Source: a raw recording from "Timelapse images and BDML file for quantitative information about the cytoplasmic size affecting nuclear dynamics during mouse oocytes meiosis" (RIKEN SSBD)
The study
The authors follow live mouse oocytes with normal, experimentally halved or doubled cytoplasm through meiosis I by 3D confocal time-lapse, to test how cytoplasm size affects the acentrosomal spindle and chromosome alignment.

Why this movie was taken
It is one of many recordings, in a set used to track chromosomes and their alignment through kinetochores. This oocyte's cytoplasm size is not recorded. Magenta: chromosomes (H2B-mCherry). Green: kinetochores (2mNeonGreen-CENP-C). The spindle is unlabelled and may be seen side-on, tilted or end-on. Single panel, 30 µm field, smaller than the cell; 0.119 µm per pixel. 61 frames, 3 min apart as listed by the archive, 0 to 180 min from the first frame shown; no printed clock. Time of nuclear envelope breakdown is not recorded, and the movie may cover only part of meiosis I. Each frame is a lightly smoothed maximum projection of 17 planes 1 µm apart, with fixed contrast, so depth is lost. The series was reversed because companion files are numbered backwards; its direction is inferred, not confirmed. Whole-field shifts may be microscope re-centring (inferred).

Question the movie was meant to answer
How are the chromosomes and their kinetochores arranged, and does the position of any chromosome relative to the others change over time?

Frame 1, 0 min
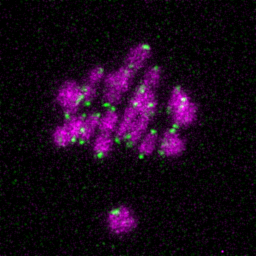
The system is the meiosis I division machinery of a mouse oocyte. It normally has 20 bivalents, each a pair of homologous chromosomes held together by crossovers and arm cohesion. In each homologue the two sister kinetochores usually act together, so a bi-oriented bivalent is pulled toward opposite poles from its two ends. The oocyte lacks centrosomes; other work shows that microtubules self-organise around the chromosomes into a spindle, while kinetochores gain and correct attachments over hours. The study asks how cytoplasm size affects this alignment.

Most chromosomes already form a loose group about 17 µm across, but not a compact metaphase plate. Several bivalents are elongated and roughly parallel, and some carry CENP-C spots at opposite ends, about 3 µm apart in the clearest case. They are probably under tension along a common, tilted spindle axis, although the spindle itself is unseen and overlapping chromosomes prevent a full count.

One chromosome lies alone, about 6 µm from the group's nearest edge. Its visible CENP-C signal is clustered on the side facing the others, as expected if it sits near or beyond a pole with its kinetochores directed inward. That attachment state is a guess, and a single frame cannot show whether it is arriving, stuck or leaving.

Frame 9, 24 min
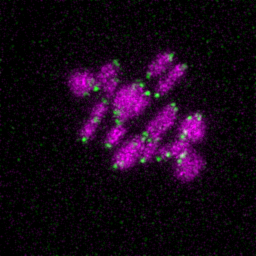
The lone chromosome joins the others, answering the earlier question: it was arriving. Its gap to the group closes steadily, from about 6 µm edge to edge to visible contact by about 18 min, and it ends at one flank of the array. Its CENP-C signal leads throughout, so microtubules probably pull or carry it by its kinetochores, rather than pushing on its arms. This kinetochore-first movement also fits the inferred time order. At roughly 0.3 µm/min, the approach is far slower than dynein's top speed and may be limited by microtubule growth, attachment or drag. No CENP-C is visible on its far side, so it is probably not yet bi-oriented.

Meanwhile, the other bivalents sort into a clearer oblique, plate-like array. Two neighbours, staggered earlier, now lie side by side, with CENP-C at opposite ends about 3.4 and 4.7 µm apart. This strengthens the case for bi-orientation under tension, although alignment remains incomplete.

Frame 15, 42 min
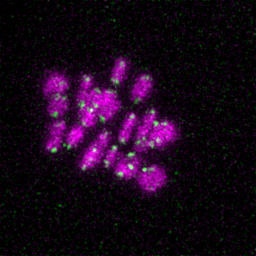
The bivalents stay in a loose, plate-like array, while the assembly probably reorients in depth rather than aligning further. Many long axes turn together toward a steeper angle, by roughly 15 to 25°, mostly after 33 min, as expected if they share one spindle. Over the interval, the two side-by-side bivalents followed earlier shorten between their CENP-C ends from about 3.4 and 4.7 µm to 2.3 and 2.9 µm, and a gap opens between them. Tilting toward end-on could explain this foreshortening and unmask overlapping neighbours. Reduced tension is possible, but the spots stay at opposite ends. One long body still spans almost 5 µm, but it carries four CENP-C spots along its length, so it may be two overlapping bivalents rather than one under tension. These projected lengths therefore cannot measure tension alone.

The rounded chromosomes at both flanks keep their clearest CENP-C on sides facing the array, so neither shows clear bi-orientation. The one at the lower flank remains peripheral rather than moving inward, suggesting that joining the array did not itself complete alignment.

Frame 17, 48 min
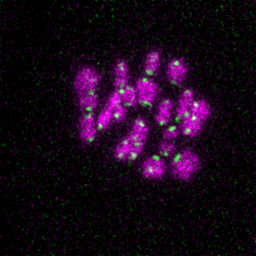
The bivalents keep reorienting together while crowded neighbours slide apart, so the array becomes more open rather than more compact. Several long axes steepen by a further 5 to 15°. Three clear bivalents also shorten between their opposed CENP-C ends, for example from about 3.1 to 2.6 µm in the centre, supporting the shared tilt in depth. The roughly 4 µm displacement of the whole group mostly precedes 45 min and may be re-centring.

The crowded upper-middle clump resolves. Its rounded bivalent now carries CENP-C on opposite sides, about 2.7 µm apart, consistent with bi-orientation. Above the lower flank, two faint H2B masses become distinct, with CENP-C at their outer ends about 3 µm apart. They may be one stretched bivalent, or two chromosomes unmasked by tilting, so homologue separation cannot be claimed.

The rounded chromosome at the lower flank stays peripheral, with its clear CENP-C still facing inward; its alignment has not visibly advanced.

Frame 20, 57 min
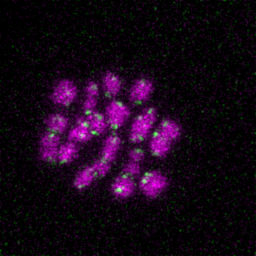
The bivalents keep changing neighbours without compacting into a tight plate: the array still measures about 15 by 18 µm. Below its centre, two crowded bivalents slide past each other from partly side by side to nearly end to end, forming a chain about 7 µm long. This pair was the long, four-spotted body seen at 42 min, which therefore was probably two overlapping bivalents. At the upper flank, the rounded chromosome separates from those below it. Unequal microtubule pulling and release of crowding could cause this, although tilting can also unmask chromosomes in projection.

The central rounded bivalent keeps CENP-C on opposite sides, about 3 µm apart, strengthening the case for stable bi-orientation. The two faint masses travel together and look bridged again, favouring one stretched bivalent. Bivalent axes rock steeper, then back, so the earlier shared turn does not simply continue.

The lower-flank rounded chromosome remains peripheral, its CENP-C still facing inward. The group's shift of roughly 4 µm, mostly before 51 min, may be re-centring.

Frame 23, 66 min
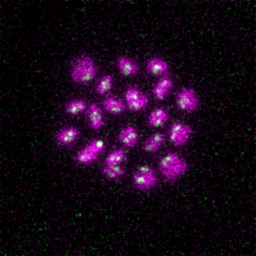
The whole bivalent array probably turns until its spindle axis points nearly along the line of sight, giving an almost end-on view. Opposed CENP-C spots close together in most bivalents at once, mainly by 63 min: from about 2.7 to 1 µm in the central rounded bivalent. Simultaneous loss of tension is less likely, because the bodies also foreshorten and separate across a disc 16 to 17 µm wide. This suggests that much of the earlier "sliding" was unmasking by rotation.

About 20 bodies are now distinguishable, matching 20 bivalents and giving no sign of homologue separation, though two crowded spots near the lower edge make the count uncertain. The two faint masses shorten into one body, supporting a single stretched bivalent. One lower-left body stays long, so it may lie off-axis or be two overlapping chromosomes.

Several edge bivalents, including the late arrival, carry CENP-C on their inner sides, with arms probably splayed outward. The earlier inference that inward CENP-C meant incomplete bi-orientation is therefore weakened, since depth is hidden.

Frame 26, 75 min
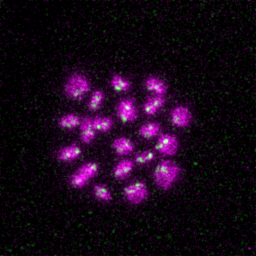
The spindle probably stays nearly end-on, so the bivalents remain spread across a disc about 15 to 16 µm wide while individual ones shift within it. Opposed CENP-C spots stay close together in projection, mostly about 1 to 1.5 µm apart, so this view cannot measure tension.

The clearest rearrangement is at the lower edge: two crowded bivalents part steadily, their centres going from about 1.6 to 3.8 µm apart. Most neighbours keep their order, favouring local sliding over another whole-spindle turn, though tilting may contribute. Twenty separate bodies now strengthen the count and argue against homologue separation.

Several large peripheral bivalents, including the late arrival, keep CENP-C inward and arms outward, probably because spindle microtubules hold kinetochores while excluding bulky arms. Other work describes a prometaphase belt of chromosomes around the mouse oocyte spindle; here bivalents also occupy the interior, so the array is not a hollow ring, although depth is hidden. The group's net shift of about 2 µm may be re-centring.

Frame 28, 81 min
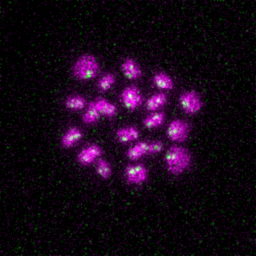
The bivalents keep shifting locally within a stable, nearly end-on array, with no sign that homologues are separating. Twenty bodies remain distinguishable across a disc still about 15 to 18 µm wide, and opposed CENP-C spots mostly lie 1 to 1.5 µm apart.

Several neighbours now draw closer. Near the lower centre, the small bivalent and its neighbour go steadily from about 2.9 to 2 µm between centres and touch end to end. Another pair above them closes from about 2.9 to 2.2 µm, mainly after 78 min. Unequal microtubule forces probably move bivalents individually, although changes in tilt could contribute. The lower-edge pair that parted earlier stays about 4 µm apart, so that rearrangement persists.

The long lower-left body shortens from roughly 3.8 to 3 µm without splitting, favouring one off-axis bivalent turning toward end-on over two overlapping chromosomes. The large peripheral bivalents, including the late arrival, keep CENP-C inward, so this edge arrangement is sustained. The group's back-and-forth displacement may be re-centring.

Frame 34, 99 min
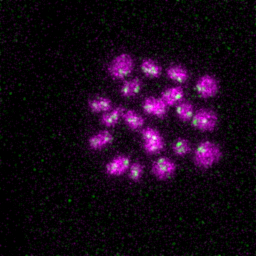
The bivalents keep exchanging neighbours within a nearly end-on array, so these contacts look transient rather than fixed. Near the lower centre, the small bivalent loses its end-to-end contact as its partner moves away, from about 2 to 3 µm between centres. That partner closes on the bivalent above it, mostly after 90 min, and the two now overlap. The lower-edge gap that seemed persistent also narrows, from about 4.4 to 3.7 µm, mainly after 93 min, though the two do not meet.

Along the upper edge, the large flank bivalent draws toward its neighbour, from about 5 to 3.4 µm, while other pairs part. This mixture suggests unequal microtubule forces on individual bivalents, though slight tilting may contribute.

The disc stays about 15 by 17 µm, opposed CENP-C spots remain mostly 1 to 1.5 µm apart, and the large edge bivalents keep their CENP-C inward. Following the overlapping pair preserves the count of 20, without sign of homologue separation. The group's drift of roughly 3 µm may be re-centring.

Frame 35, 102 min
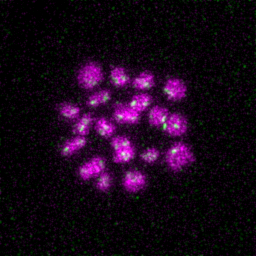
The bivalents hold their nearly end-on array, but several swivel or tilt individually within 3 min, so they are not rigidly locked together. Along the lower-left edge, two bivalents lengthen as their opposed CENP-C signals go from about 1.5 to 2 µm or slightly more apart. The bivalent next to the late arrival keeps its spots only about 1.2 µm apart, so the change is not array-wide. Partial tilting toward side-on is the likeliest cause, though extra tension is possible.

Near the lower centre, the small bivalent's long axis turns sideways. At the lower edge, another swings from beside its neighbour to partly below it, keeping about 2.1 µm between centres. Uneven microtubule pulling probably drives these turns.

The overlapping pair stays together, neighbour order is kept and the disc remains 15 to 16 µm wide, so homologues show no sign of separating. The group's common displacement of roughly 3.6 µm is probably re-centring.

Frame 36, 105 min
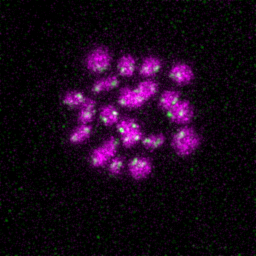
The spindle probably begins to tilt away from end-on, because opposed CENP-C spots spread apart in many bivalents at once and mostly along a similar oblique axis. Spacing grows from about 0.8 to 1.4 µm in the bivalent left of centre, 1.1 to 1.5 µm in the upper member of the overlapping pair and 1.6 to 2.1 µm in the one beneath the upper-left flank. The long lower-left bivalent stretches most, from about 2.2 to 3.2 µm. Rising tension could add to this, but projection cannot separate the two.

The individual swivels noted at 102 min may therefore partly be the start of this shared tilt. Still, a lower-left edge bivalent shortens slightly, so local movement continues. At the lower edge, the small bivalent and its larger neighbour draw closer, from about 3.6 to 2.8 µm.

The array stays about 16 µm wide, with 20 bodies and no sign that homologues separate. The common shift of roughly 2 µm may be re-centring.

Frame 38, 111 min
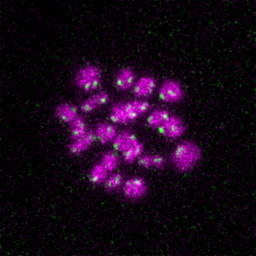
The spindle probably continues tilting away from end-on: several bivalents show wider CENP-C spacing along similar oblique axes. Spacing rises from about 1.6 to 2.3 µm in the upper member of the central overlapping pair, and from 1.3 to about 1.8 µm in the small bivalent toward the late arrival, in both cases through the whole interval. However, the bivalent beside the late arrival stays near 1.3 µm and the one beneath the upper-left flank near 2.1 µm, so individual tilting or tension must also vary.

The long lower-left bivalent develops a waist between two H2B lobes, consistent with stretched homologues still joined, though two overlapping chromosomes cannot be excluded.

Neighbours also rearrange. Two lower-left edge bivalents close from about 2.7 to 1.9 µm between centres, completing a chain of three, while along the upper edge a gap opens from about 3.2 to 4.3 µm after 108 min. The array remains about 16 to 17 µm wide with 20 bodies, giving no sign of anaphase. The common 2 µm shift may be re-centring.

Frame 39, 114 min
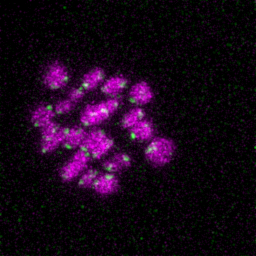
The spindle probably tilts faster away from end-on, because CENP-C spots spread apart in most bivalents within these 3 min along a common oblique axis. Spacing grows from about 1.3 to 2.5 µm in the upper bivalent of the left-edge chain, 1.3 to 2 µm in one at the upper edge and 1.2 to 2 µm in the small lower-edge bivalent. The small bivalent toward the late arrival swings from nearly crosswise into this direction, as expected if they share a spindle axis.

The bivalent beneath the upper-left flank changes most, from about 2 to over 3 µm, with two H2B lobes joined by a thinner bridge. Extra tension on it is possible. The long lower-left bivalent loses its obvious waist, favouring one joined bivalent over two overlapping chromosomes.

The left-edge chain now overlaps more, so 20 bodies can no longer be confidently counted, but nothing suggests anaphase. The array stays about 17 µm wide, and the late arrival keeps its main CENP-C signal inward. The 3 µm common shift may be re-centring.

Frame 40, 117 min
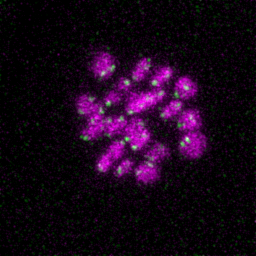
The bivalents' shared tilt away from end-on stalls or slightly reverses, since CENP-C spacing no longer widens across the array. It falls from about 2.5 to 1.9 µm in the upper bivalent of the left-edge chain and from 2.1 to 1.6 µm in the one above the late arrival, while the long lower-left bivalent stays near 4 µm. Small rocking of the spindle fits better than steadily rising tension. The bivalent beneath the upper-left flank stays stretched at over 3 µm, its H2B lobes now barely bridged, but this alone is not homologue separation.

Local rearrangement continues. The late arrival moves about 0.7 µm inward relative to the group and now touches its neighbour, with CENP-C still inward, narrowing the array from about 18 to 17 µm. That neighbour parts from the bivalent on its other side, from about 2 to 2.5 µm, exposing the opposed CENP-C of that bivalent. The lower-edge pair also reopens, from about 2.1 to 2.7 µm. Uneven microtubule forces probably contribute. The roughly 5 µm common shift is probably re-centring.

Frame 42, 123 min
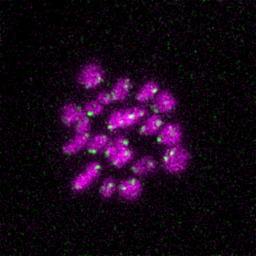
The spindle's tilt now fluctuates without a sustained trend while neighbouring bivalents loosen. CENP-C spacing stays near 1.5 µm in the bivalent above the late arrival and falls from about 3.9 to 3.3 µm in the long lower-left one, fitting rocking rather than steadily rising tension.

The bivalent beneath the upper-left flank also shortens, from about 3.2 to 2.7 µm, and its H2B lobes look bridged again. Its earlier near-gap was therefore not homologue separation. The left-edge chain opens lower down, and counting each of the two central clumps, which show about four CENP-C spots each, as overlapping pairs restores roughly 20 bivalents.

Along the upper edge, one bivalent leaves its neighbour (about 2.5 to 3.1 µm) and nears the next (3.1 to 2.4 µm), mostly by 120 min. At the lower edge, other pairs part by about 0.6 µm. Unequal microtubule forces probably contribute. The late arrival stays in contact with its neighbour, CENP-C inward. The group's back-and-forth displacement may be re-centring.

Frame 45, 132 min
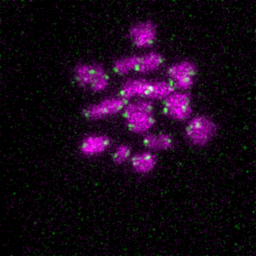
The spindle probably turns within the view and resumes tilting toward side-on, so the no-trend reading at 123 min now looks temporary. Peripheral bivalents shift together by about 15 to 20° relative to one another, and many bivalent axes turn the same way. CENP-C spacing also widens, from about 2.1 to 2.7 µm near the lower centre and 2.2 to 2.9 µm at the upper edge.

Changing overlap fits this tilt: the central pair slides from side by side to nearly end to end, spanning almost 6 µm, while two pairs near the late arrival merge in projection after 129 min. The long lower-left bivalent instead shortens, from about 3.3 to 2.5 µm between its CENP-C ends, so individual tilt or tension varies.

The late arrival loses contact with its neighbour after 129 min, from about 3 to 4 µm between centres, with CENP-C still inward. Counting the overlapping pairs still gives about 20 bivalents, with no sign of anaphase. The common shift may be re-centring.

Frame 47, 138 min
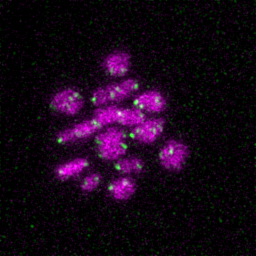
The spindle probably keeps tilting toward side-on, because CENP-C spacing widens in several bivalents while their layout hardly turns. It grows from about 2.2 to 2.6 µm in the overlapping pair beside the late arrival and 2.5 to 3.1 µm in the lower member of the central clump. The long lower-left bivalent re-extends from about 2.5 to 3.1 µm, mostly by 135 min, so its shortening at 132 min was temporary. The bivalent near the lower centre stays near 2.6 µm, arguing against uniformly rising tension.

Several bivalent axes steepen together by roughly 8 to 12°. The left elongated body now meets the central pair end to end, in a chain about 10 µm long. If the view is approaching side-on, such chains suggest bivalents still lie at different positions along the spindle, although remaining tilt could also produce them.

The late arrival stays about 4 µm from its neighbour, CENP-C inward. Counting overlaps gives roughly 20 bivalents, without sign of anaphase. The common shift may be re-centring.

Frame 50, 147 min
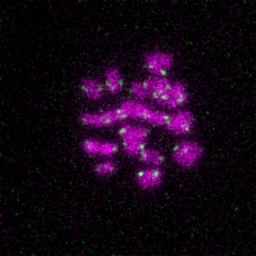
The spindle probably now turns within the view instead of tilting further. Many bivalent axes swing the same way by about 15 to 30°, mostly after 141 min, and the layout follows by roughly 7 to 12°. CENP-C spacing hardly changes, staying about 3.1 to 3.2 µm in the long lower-left bivalent and 2.4 to 2.6 µm in the small one near the lower centre, so the approach to side-on has stalled.

At the upper-left edge, a rounded body resolves by 144 min into two, about 2.7 µm apart at 147 min. Each carries its own opposed CENP-C, so overlapping bivalents have parted, not homologues.

The chain through the middle gains the bivalent on its far side, reaching about 13 µm. If the spindle axis runs along it, these bivalents remain spread between the poles, so alignment is still incomplete. On the upper side, neighbours instead crowd into one clump, hiding an exact count. The large outer bivalents keep CENP-C inward. The common shift may be re-centring.

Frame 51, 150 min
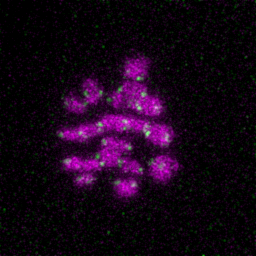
The stalled approach to side-on probably resumes slightly, with some bivalents stretching more than the shared tilt explains. CENP-C spacing widens in several bivalents, but only by about 0.2 to 0.3 µm in most, for example from 2.3 to 2.6 µm in the small one near the lower centre. The long lower-left bivalent extends much more, from about 3.1 to 4 µm, and the lower member of the central clump goes from about 2 to 2.7 µm. Stronger opposing pull or individual tilting could explain these. The long bivalent's H2B lobes remain bridged, so its homologues have not separated.

The long bivalent's inner end now meets the central clump, creating a second chain about 9 µm long below the 13 µm one, which persists. If the axis lies along them, bivalents remain spread between the poles without forming a tight plate. The upper-left pair touches again, and the layout turns little. Crowding still hides an exact count, but nothing suggests anaphase. The 3 µm common shift may be re-centring.

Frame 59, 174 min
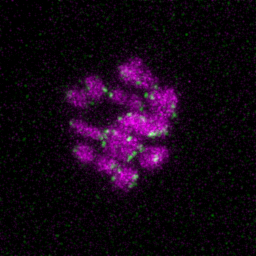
The spindle probably makes another turn, mainly between 159 and 165 min, followed by slower rearrangement. The left bivalent of the 13 µm chain swings by about 35°, and several neighbours turn the same way, whereas the layout's outline hardly rotates; tilting in depth probably contributes. The chain breaks into staggered bivalents that crowd near the centre, so its straightness was partly projection. On the upper side, a faint bivalent widens between opposed CENP-C spots from about 2.5 µm at 162 min to 3.9 µm, through tilt, tension or both.

The long lower-left bivalent draws apart into two H2B bodies by 165 min, about 3 µm apart at 174 min. Each body holds about half of its earlier H2B signal and shows clear CENP-C only at its outer end. These ends lie about 5.5 µm apart at 168 to 171 min, parallel to a neighbouring bivalent. The bodies are therefore probably its two homologues, pulled early toward opposite poles, rather than two neighbours unmasked. A thin link could remain: in aged mouse oocytes, hyperstretched bivalents can lack visible H2B in the middle before separating into univalents (PMC4507009).

The upper-left pair separates, then touches again. The array contracts slightly, from about 17 to 16 µm long, with no tight plate and no array-wide separation suggesting anaphase.

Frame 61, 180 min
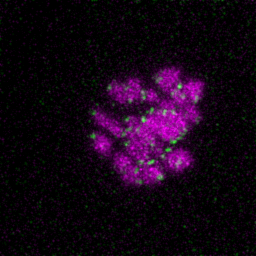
The bivalents draw only slightly closer while the spindle probably turns further within the view. The array's long dimension falls by about 0.6 µm, to roughly 15 µm, its layout turns by nearly 10°, mostly after 177 min, and the elongated left bivalent swings about 14° the same way, mostly before then.

Central bivalents are now packed into an oblique band with CENP-C along both faces, about 4 to 5 µm apart. The lower row has become nearly continuous over about 6 µm. This resembles side-by-side bi-oriented bivalents seen partly side-on, with the spindle axis probably crossing the band, although crowding prevents pairing every spot. Peripheral bivalents remain outside it, so alignment is still incomplete.

The two probable homologues of the long lower-left bivalent stay 3 to 3.5 µm apart without moving decisively poleward, and the outer one keeps its CENP-C at its outer end. Whether a thin link still joins them is unresolved. At the top, another overlapping pair parts. The recording therefore ends with neighbours still exchanging positions and no array-wide homologue separation. The roughly 3 µm common shift may be re-centring.

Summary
In mouse oocyte meiosis I, microtubules organise without centrosomes and pull paired homologues (bivalents) through their kinetochores. Here one lone chromosome, about 6 µm from the others at 0 min, travels CENP-C first and reaches the group by about 18 min. From 24 to 57 min the bivalents form a loose, plate-like array whose axes turn together. By 66 min opposed CENP-C spots close up in most bivalents at once, probably because the unseen spindle has turned nearly end-on. About 20 bodies then spread across a disc 15 to 18 µm wide, matching 20 bivalents. They keep exchanging neighbours until 102 min. From 105 min CENP-C spacing widens along a shared axis, so the spindle probably tilts back toward side-on, with pauses and further turns. By 165 min one long bivalent probably parts into its two homologues. After about 160 min the array contracts slightly, and by 180 min many bivalents pack into a band with CENP-C along both faces, while others remain outside. No array-wide homologue separation is seen, so the recording probably ends before anaphase.

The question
The movie answers this partly. Chromosomes do change relative position: the lone one joins the group (0 to 18 min), which is the clearest case, and neighbours later meet and part again (such as the small bivalent and its partner near the lower centre, touching at 81 min and about 3 µm apart by 99 min). Many bivalents carry CENP-C at opposite ends, clearest at 132 min, consistent with bi-orientation. Large peripheral ones, including the late arrival, often keep CENP-C inward. The 66 and 105 min frames best show individual bivalents; 180 min shows a partial band but not complete alignment. Projection hides depth and the spindle is unlabelled, so some apparent sliding is rotation, and tension and attachment cannot be measured. Cytoplasm size is unrecorded, so its effect cannot be judged.

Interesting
1. The lone chromosome approaches kinetochores-first at about 0.3 µm/min. This could mean lateral transport or end-on pulling toward the spindle. The movement is clear, given the inferred time order; the mechanism is a guess. Labelling microtubules and inhibiting dynein or CENP-E would test it.

2. Large edge bivalents hold CENP-C inward and arms outward through much of the end-on view (66 to 105 min). Spindle microtubules may exclude bulky arms, with chromosome size biasing position. The pattern is fairly clear, its cause uncertain. Three-dimensional tracking with chromosome-specific labels, and disrupting the chromokinesin Kid, could test this.

3. The long lower-left bivalent separates by 165 min into two bodies, each with about half its H2B signal and CENP-C only at the outer end. They are probably homologues parting early, or a hyperstretched bivalent with an invisible link, as described before univalent formation in aged mouse oocytes (PMC4507009). Confidence is moderate, because projection hides depth. By contrast, the bivalent beneath the upper-left flank nearly loses its H2B bridge at 117 min, then shortens with its bridge visible at 123 min, so stretching can reverse. Three-dimensional kinetochore tracking to anaphase and cohesin labelling would show whether the link is truly lost.

